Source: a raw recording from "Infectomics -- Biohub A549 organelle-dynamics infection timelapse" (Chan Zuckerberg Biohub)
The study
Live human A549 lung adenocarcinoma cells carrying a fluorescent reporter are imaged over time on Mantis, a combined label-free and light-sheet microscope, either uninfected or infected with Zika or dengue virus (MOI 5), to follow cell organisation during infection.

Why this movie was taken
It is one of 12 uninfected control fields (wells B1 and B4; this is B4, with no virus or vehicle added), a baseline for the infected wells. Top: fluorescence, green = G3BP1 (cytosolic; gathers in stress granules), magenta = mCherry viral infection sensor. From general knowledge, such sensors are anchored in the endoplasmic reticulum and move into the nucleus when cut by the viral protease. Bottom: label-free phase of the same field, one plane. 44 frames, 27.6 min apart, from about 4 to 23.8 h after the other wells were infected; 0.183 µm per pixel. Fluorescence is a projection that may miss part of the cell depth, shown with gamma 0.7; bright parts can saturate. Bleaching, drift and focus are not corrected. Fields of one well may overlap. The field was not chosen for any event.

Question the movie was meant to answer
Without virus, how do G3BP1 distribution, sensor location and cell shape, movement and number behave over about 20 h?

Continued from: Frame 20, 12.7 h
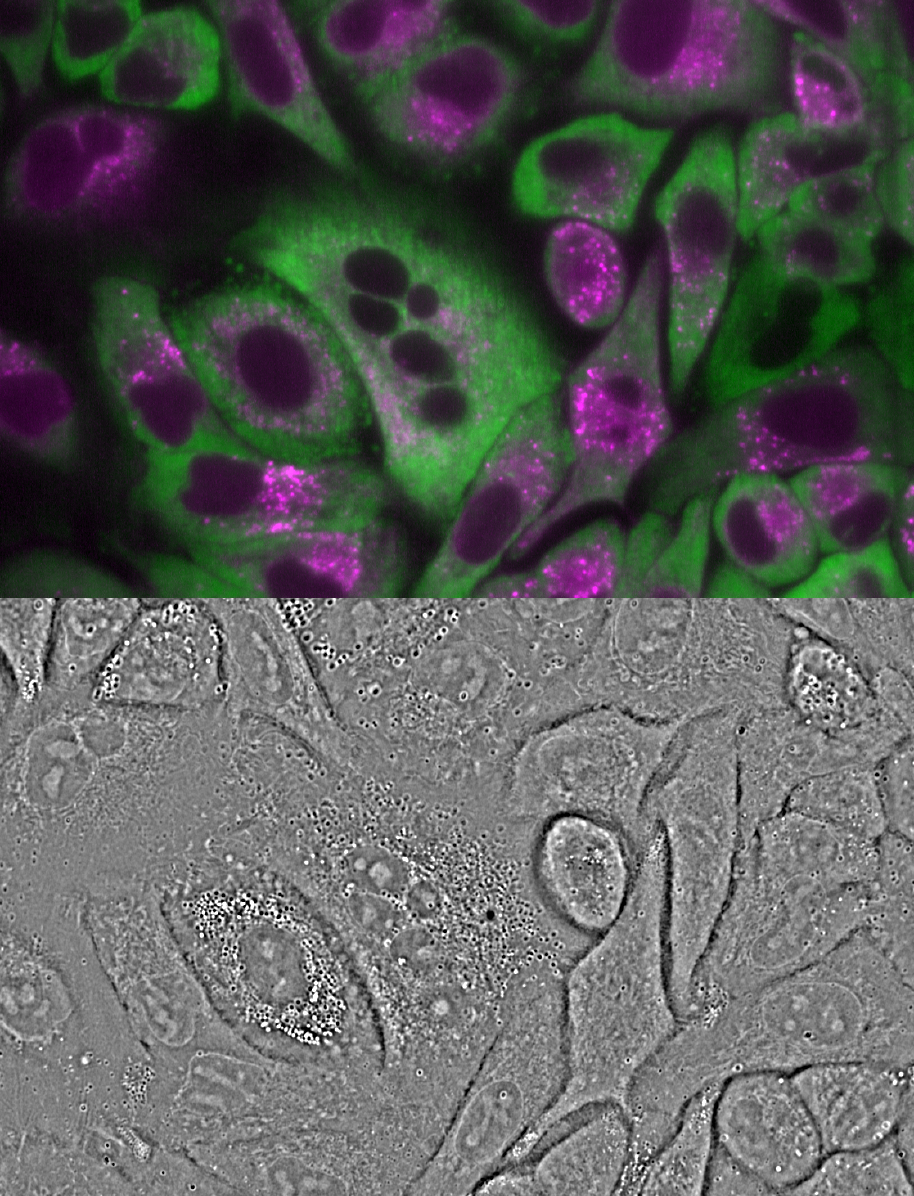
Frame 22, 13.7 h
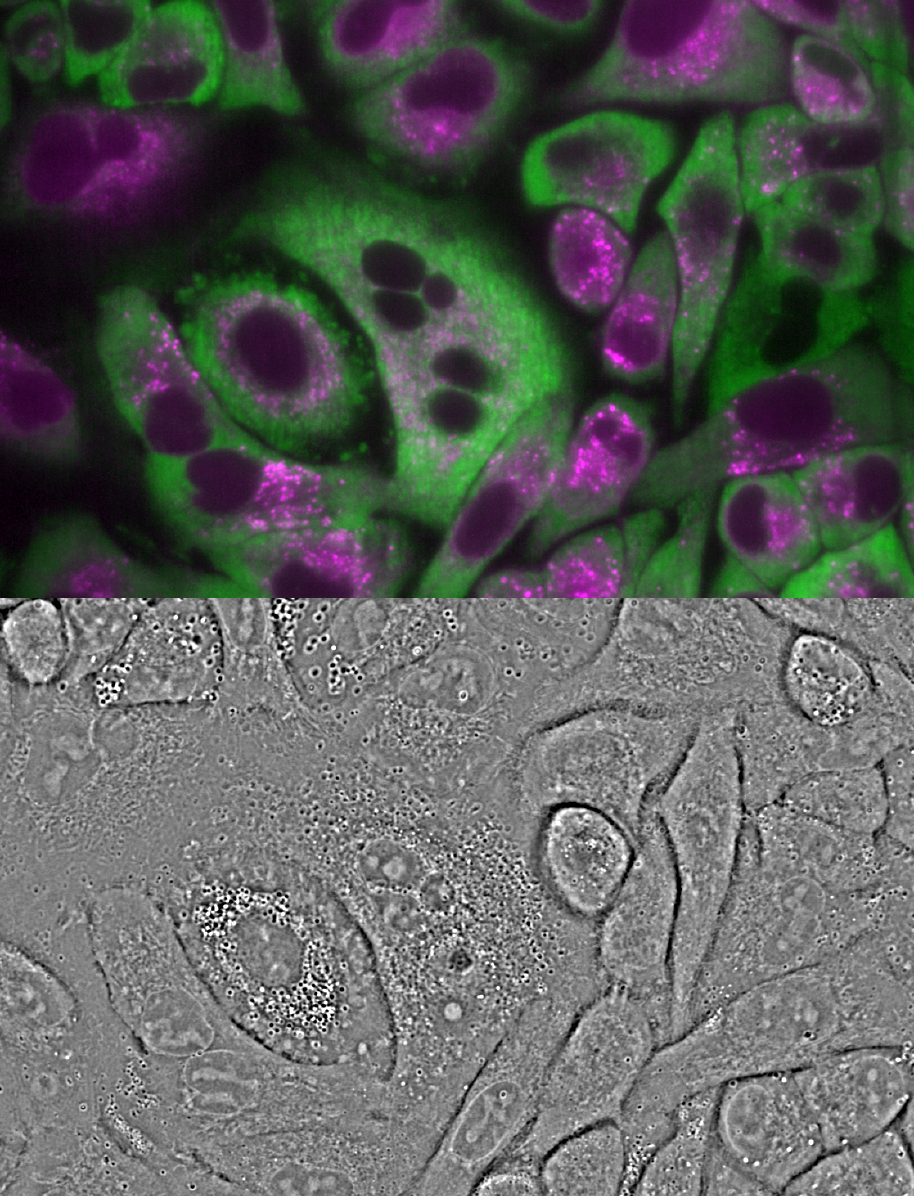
The elongated cell beneath the compact cell was indeed entering mitosis at 12.7 h. By 13.2 h it has pulled in both long ends and become two lobes joined at a narrow waist, as an actomyosin ring would produce. The bar excluding both reporters in the upper lobe is probably condensed chromatin, fitting late anaphase or telophase. By 13.7 h the daughters have separated and are respreading. The upper one already carries diffuse sensor over its probable nucleus, while most puncta went to the lower, again suggesting stochastic inheritance. At the upper-left edge another cell has rounded, perhaps for mitosis.

The oval cell keeps retracting, widening the gap beside the giant cell. Its G3BP1 dots become a fringe of knobs matching lumps in phase, which supports blebs or retraction remnants over stress granules.

The giant cell's five nuclei move apart into groups of three and two, all still excluding G3BP1. Over the upper nucleus of the pair, whose nucleolus was faintly visible at 13.2 h, a dark, granular body about 4 µm wide appears in phase by 13.7 h, perhaps a young vacuole. The compact cell remains unlysed.

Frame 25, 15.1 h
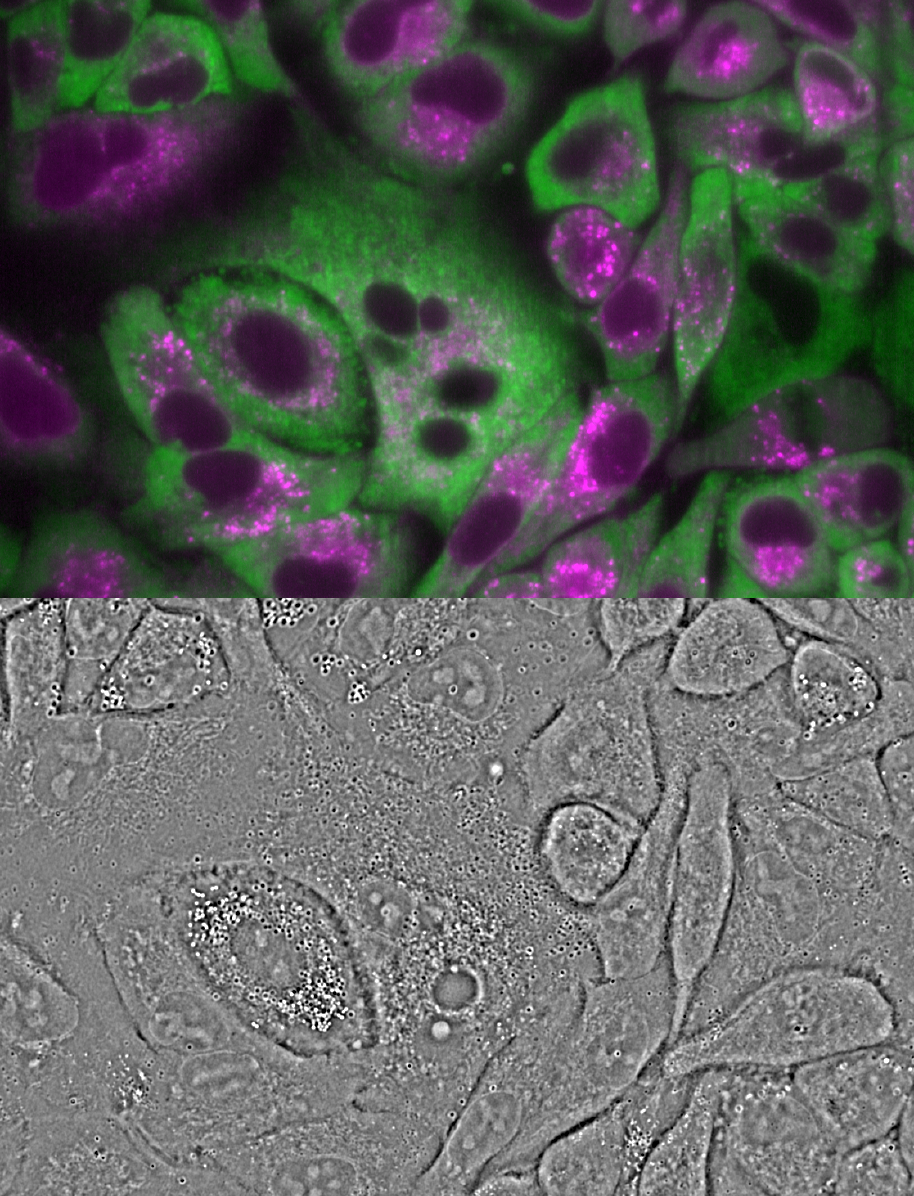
Mitosis and respreading run side by side. The large cell at the upper edge is still spread at 14.1 h, rounds with its nuclear outline lost by 14.6 h, and has become two compact daughters by 15.1 h. The broad lower-right cell then loses its large nuclear outline and pulls in its flanks, probably entering mitosis; a faint band poor in both reporters may be chromosomes.

The previous pair rebuilds interphase form. In the lower daughter, several small sensor-containing compartments give way to one smooth nucleus by 14.6 h, presumably as the reforming envelope unifies and expands, while puncta gather on one side. The upper daughter extends a thin process.

The oval cell respreads, losing its knobs and closing the gap, which further supports reversible blebbing over stress granules.

In the giant cell, the dark body becomes a smooth, round vacuole that swells from about 6 µm at 14.1 h to about 8 µm at 15.1 h. It lies on a profile that showed an elongated nucleolus until 13.2 h, so it is overlapping, pressing or arising within a genuine nucleus, whose nucleolus can no longer be seen.

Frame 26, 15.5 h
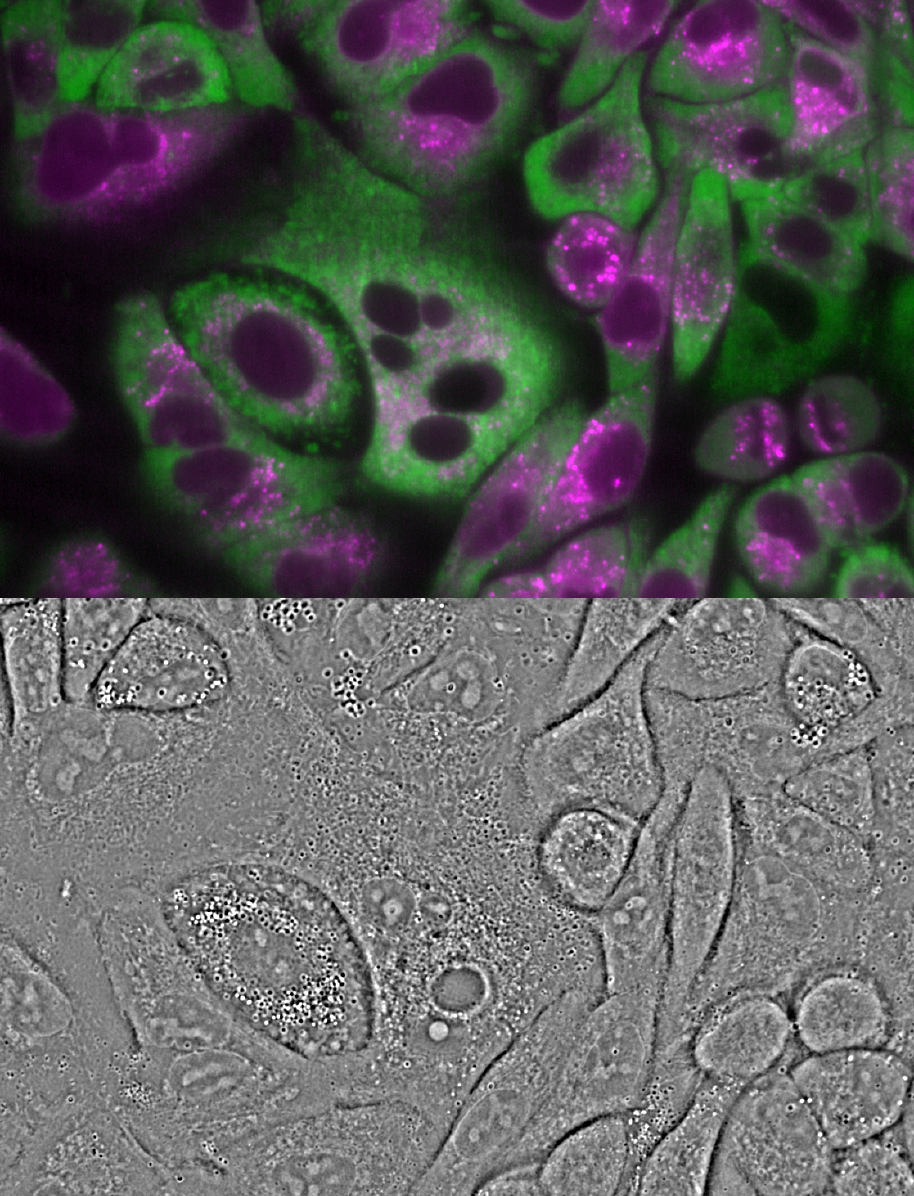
The broad lower-right cell has completed the mitosis suspected at 15.1 h, passing from a flattened cell without a nuclear outline to two rounded daughters in one interval. Each daughter holds a bar that excludes both reporters, probably still-compact chromatin in late anaphase or telophase. Sensor puncta line both bars, so this division shares them more evenly than the earlier skewed ones.

The upper-edge daughters are already respreading. One draws out into a point, and the other flattens and regains a G3BP1-free nucleus. At the upper left, the granule-rimmed cell stays spread with an elongated, G3BP1-free nucleus, so it shows no sign of entering mitosis.

In the giant cell, all five profiles exclude G3BP1 again. The vacuole has grown to about 9 µm and forms the dark core of its profile. Sensor there has fallen to roughly 60% of its 13.2 h level while the other nuclei hold theirs, as expected if sensor-free fluid displaces or replaces nuclear contents. The cell's G3BP1 margin seems to shrink while its granules stay spread in phase, so a depth shift is likelier than contraction. No clear stress granules form.

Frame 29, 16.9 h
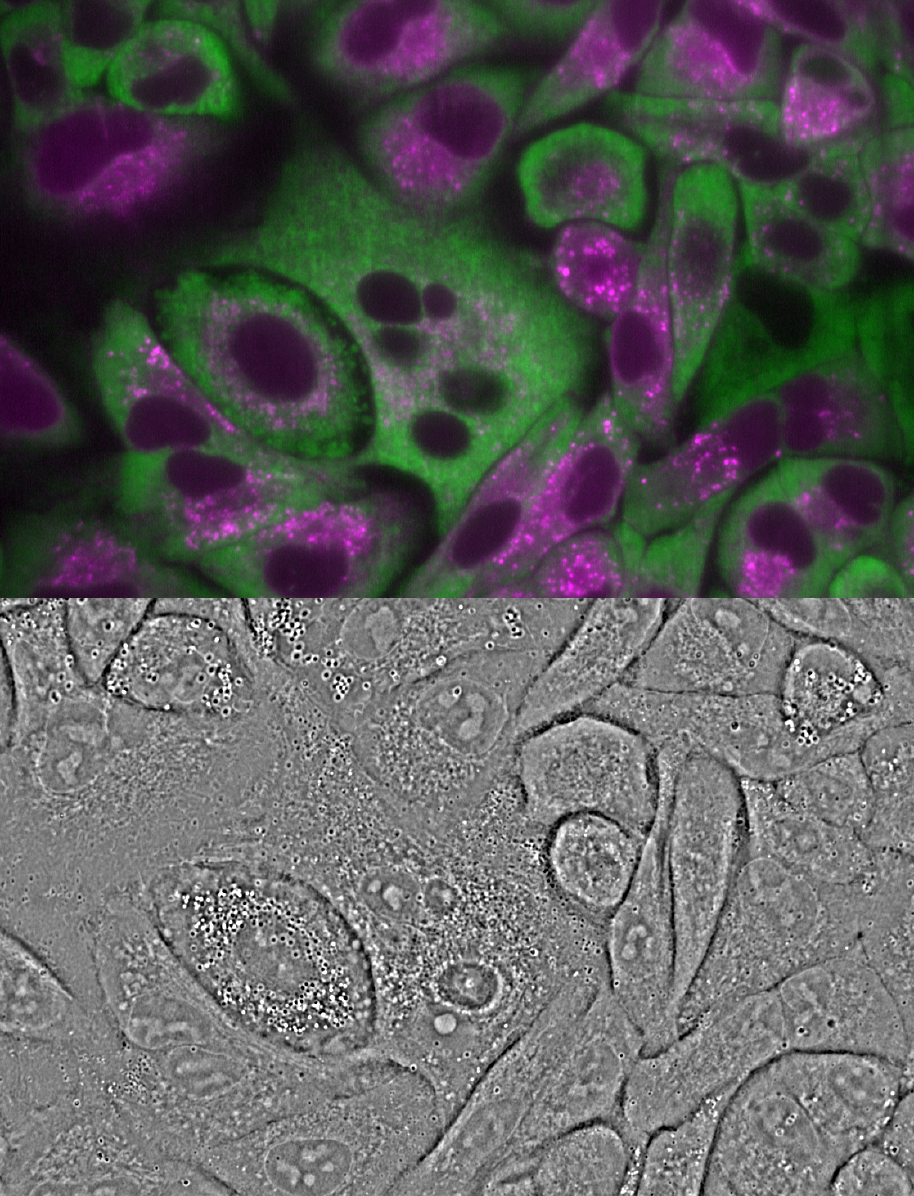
The newest daughters return to interphase quickly, while the giant cell's vacuole reaches its peak and starts to collapse. By 16.0 h both lower-right daughters have flattened and replaced their chromatin bars with smooth, G3BP1-free nuclei carrying diffuse sensor, again without virus. The left daughter then elongates toward the spindle cell, its puncta clustered beside the nucleus.

In the giant cell, the vacuole stays smooth and keeps swelling to about 10 µm at 16.4 h, when sensor over its profile is less than half the 13.2 h level. By 16.9 h its rim is wrinkled and its interior granular, and both reporters return: G3BP1 signal over it roughly doubles in one interval. The vacuole has probably lost fluid and let cytoplasm move back over that region, though a depth shift could contribute. The giant cell's right margin advances a few micrometres meanwhile; its apparent lower advance partly restores what the depth shift at 15.5 h hid.

Above the compact cell, the neighbour withdraws its upper extension by 16.4 h and blurs its nuclear outline, fitting contraction or early mitotic rounding. No clear stress granules form.

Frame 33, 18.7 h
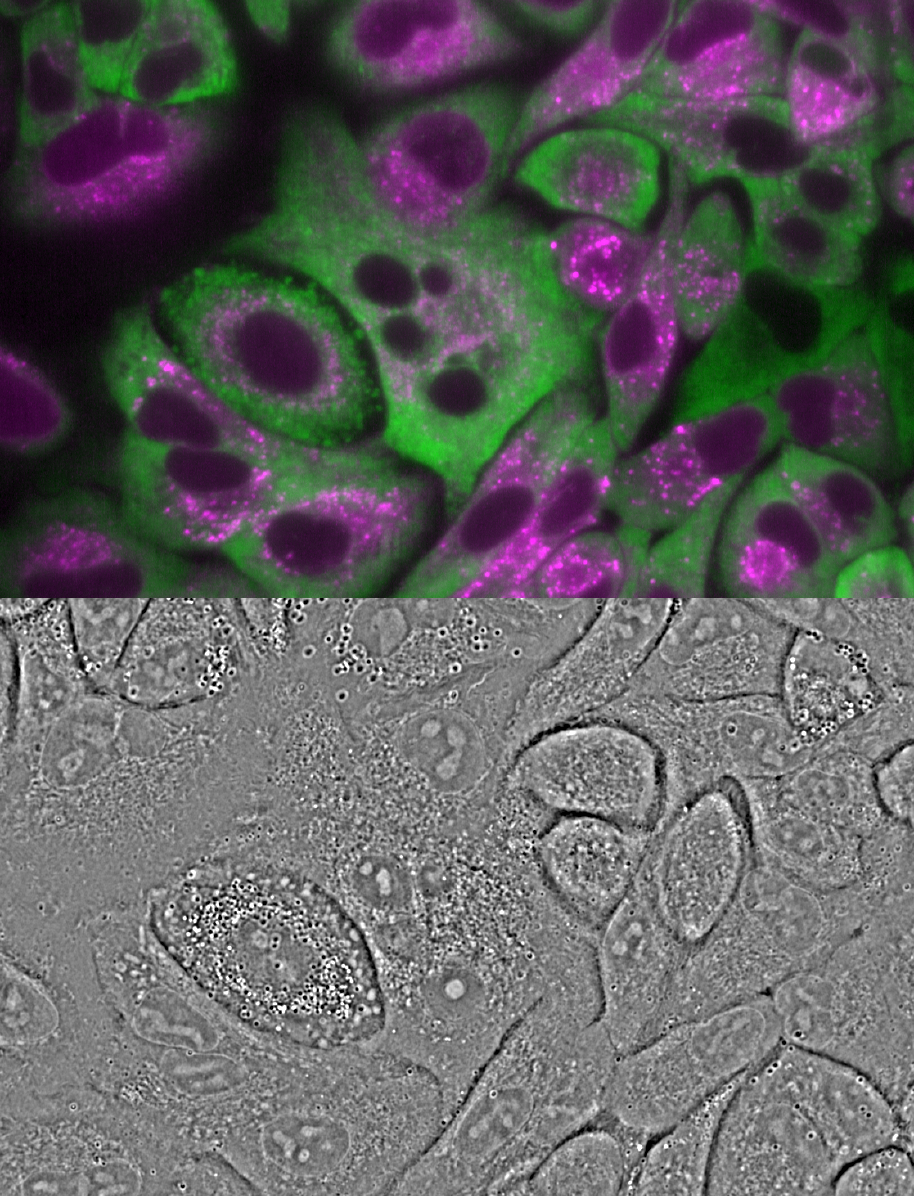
The giant cell finishes losing its vacuole, and apparently one nucleus with it. The body crumples through 17.8 h and is gone from phase by 18.3 h, while G3BP1-containing cytoplasm closes over its dark profile, leaving only small irregular gaps and strands of sensor-bearing membrane. Drainage or fusion with other compartments could explain this. Four G3BP1-free nuclei remain. The fifth profile had a nucleolus until 13.2 h, yet no nucleus reappears once the vacuole has gone, so that nucleus has probably degenerated, ruptured or been broken down; displacement out of the imaged depth is possible but less likely.

The long G3BP1-rich cell near the compact cell keeps its shape and nucleus through 18.3 h, then shortens into an oval by 18.7 h. Its nuclear outline disappears and sensor puncta spread through its centre, fitting mitotic entry.

The compact cell becomes angular and spreads against its neighbours, its puncta ringing a smooth sensor-filled centre, probably the nucleus. Renewed adhesion argues against my suspicion that it was dying. The neighbour above it re-extends its pointed end without dividing, again favouring motility. The oval cell's marginal G3BP1 knobs return, still matching lumps in phase, while interior G3BP1 stays dispersed.

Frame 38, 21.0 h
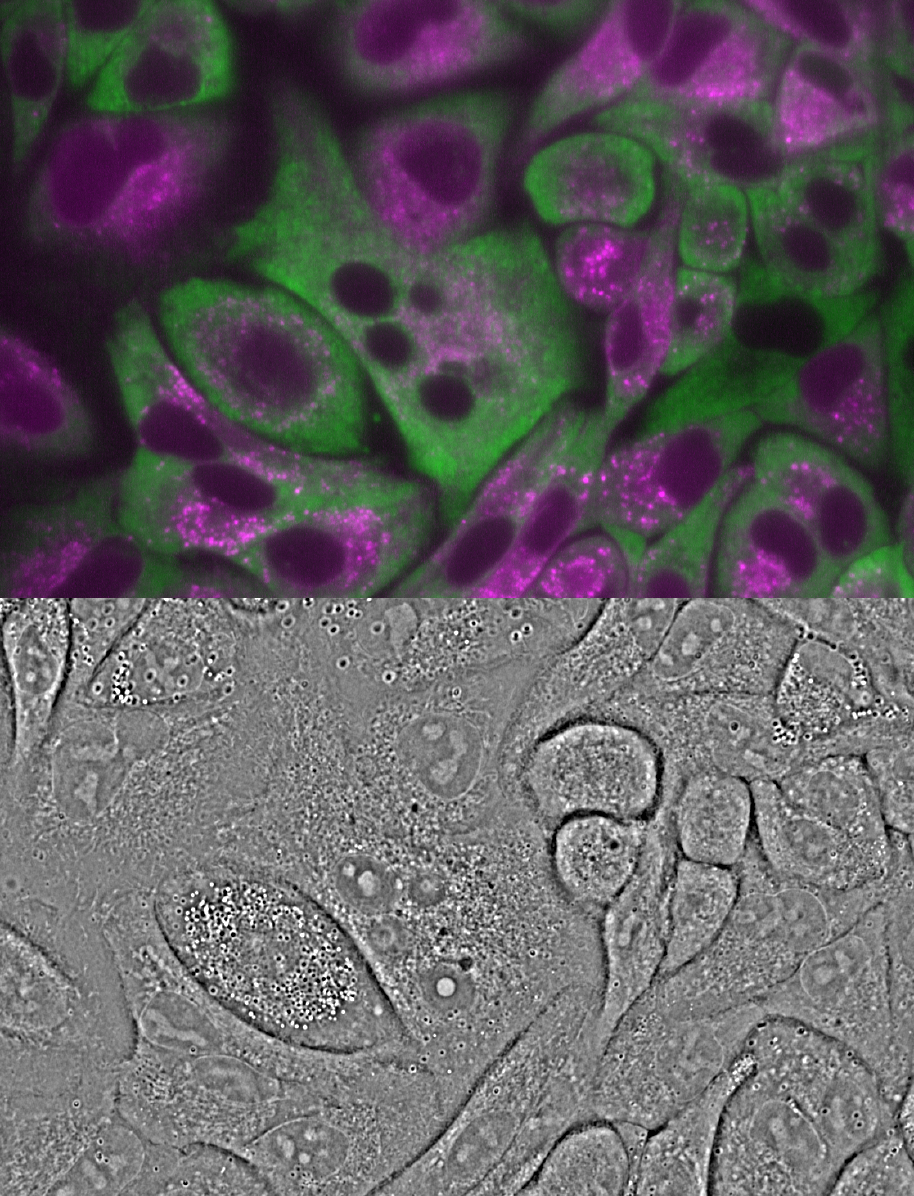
The long cell beside the compact cell was entering mitosis at 18.7 h, as suspected. By 19.2 h it has become two blebbing daughters, and by 19.7 h they are smooth and separate. Both keep some sensor puncta. They re-adhere slowly, staying small and thick-edged at 21.0 h, though the lower one elongates and regains a G3BP1-poor nucleus. The upper one's nucleus is still unclear, perhaps hidden by overlying cytoplasm.

The oval cell's marginal G3BP1 dots persist through 19.7 h, nearly disappear by 20.1 h, return along its lower flank at 20.6 h and fade again by 21.0 h. Turnover within one interval, confined to an edge that is also moving, again favours blebbing over stress granules. Its granules now overlie the nucleus, suggesting thicker cytoplasm, although focus may contribute.

The giant cell keeps four nuclei. Irregular, partly G3BP1-poor patches containing some sensor persist where the vacuole and the fifth nucleus were, perhaps their remnants, and a small dark inclusion grows there from 20.6 h; no fifth nucleus re-forms. The cell above the compact cell withdraws its point and rounds by 21.0 h without dividing; motility or early mitosis could explain this.

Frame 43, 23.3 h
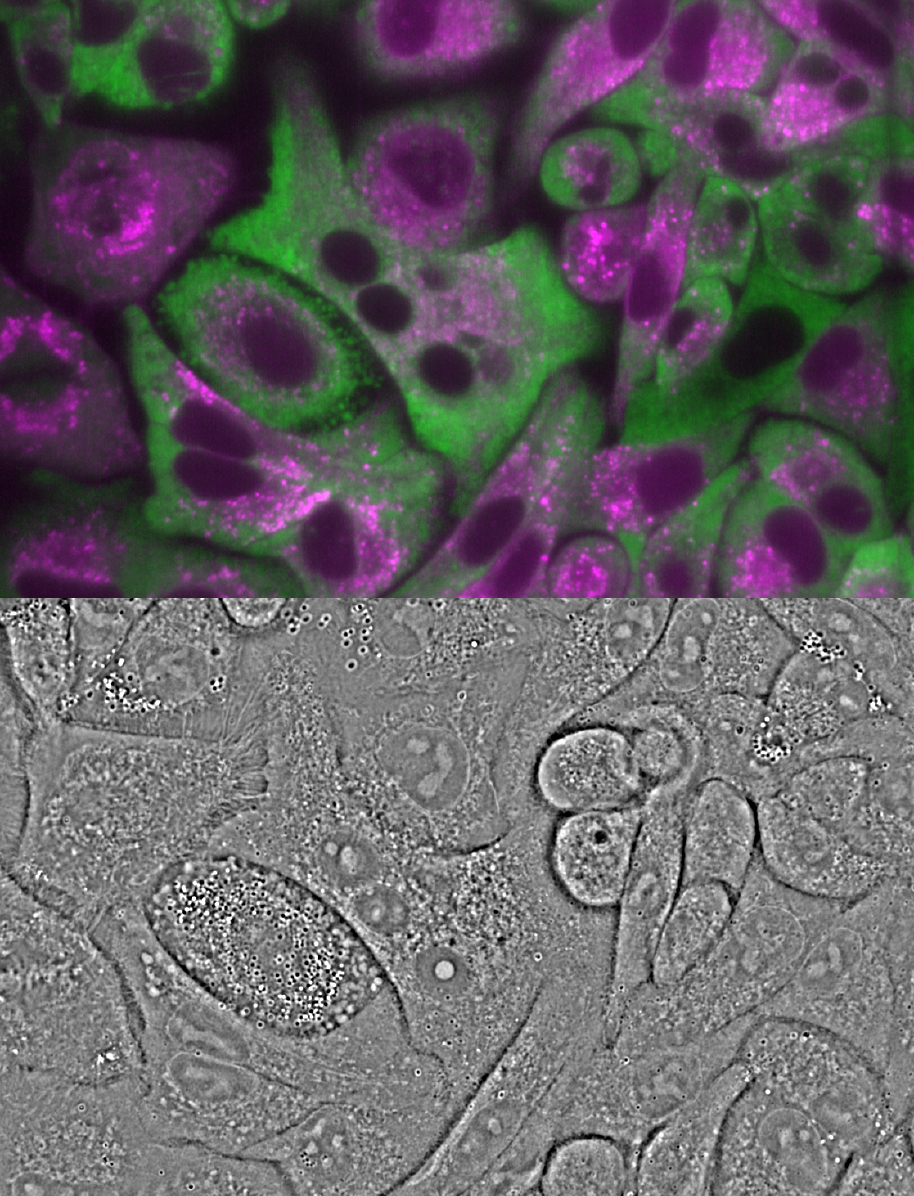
Division continues to the end of this uninfected series, now in two large, flat cells at the left. Both keep sensor-filled nuclei through 22.9 h. By 23.3 h the left-edge cell has a band across its centre in phase, poor in both reporters and ringed by sensor puncta, probably a metaphase plate. The one above it has lost its nuclear outline and pulled in its edges, leaving thin strands that are probably retraction fibres, fitting nuclear envelope breakdown.

The cell above the compact cell rounds around an irregular G3BP1-poor centre by 22.9 h, then appears as two unequal round bodies at 23.3 h. This favours mitosis over motility alone, though the smaller body could be a large bleb. Below, the upper respreading daughter now shows a clear G3BP1-poor nucleus.

The oval cell's marginal G3BP1 knobs return by 21.5 h, fade at 22.9 h and reappear at 23.3 h, again reversible and edge-bound. The giant cell stays multinucleate, its smallest nuclear profile dimming.

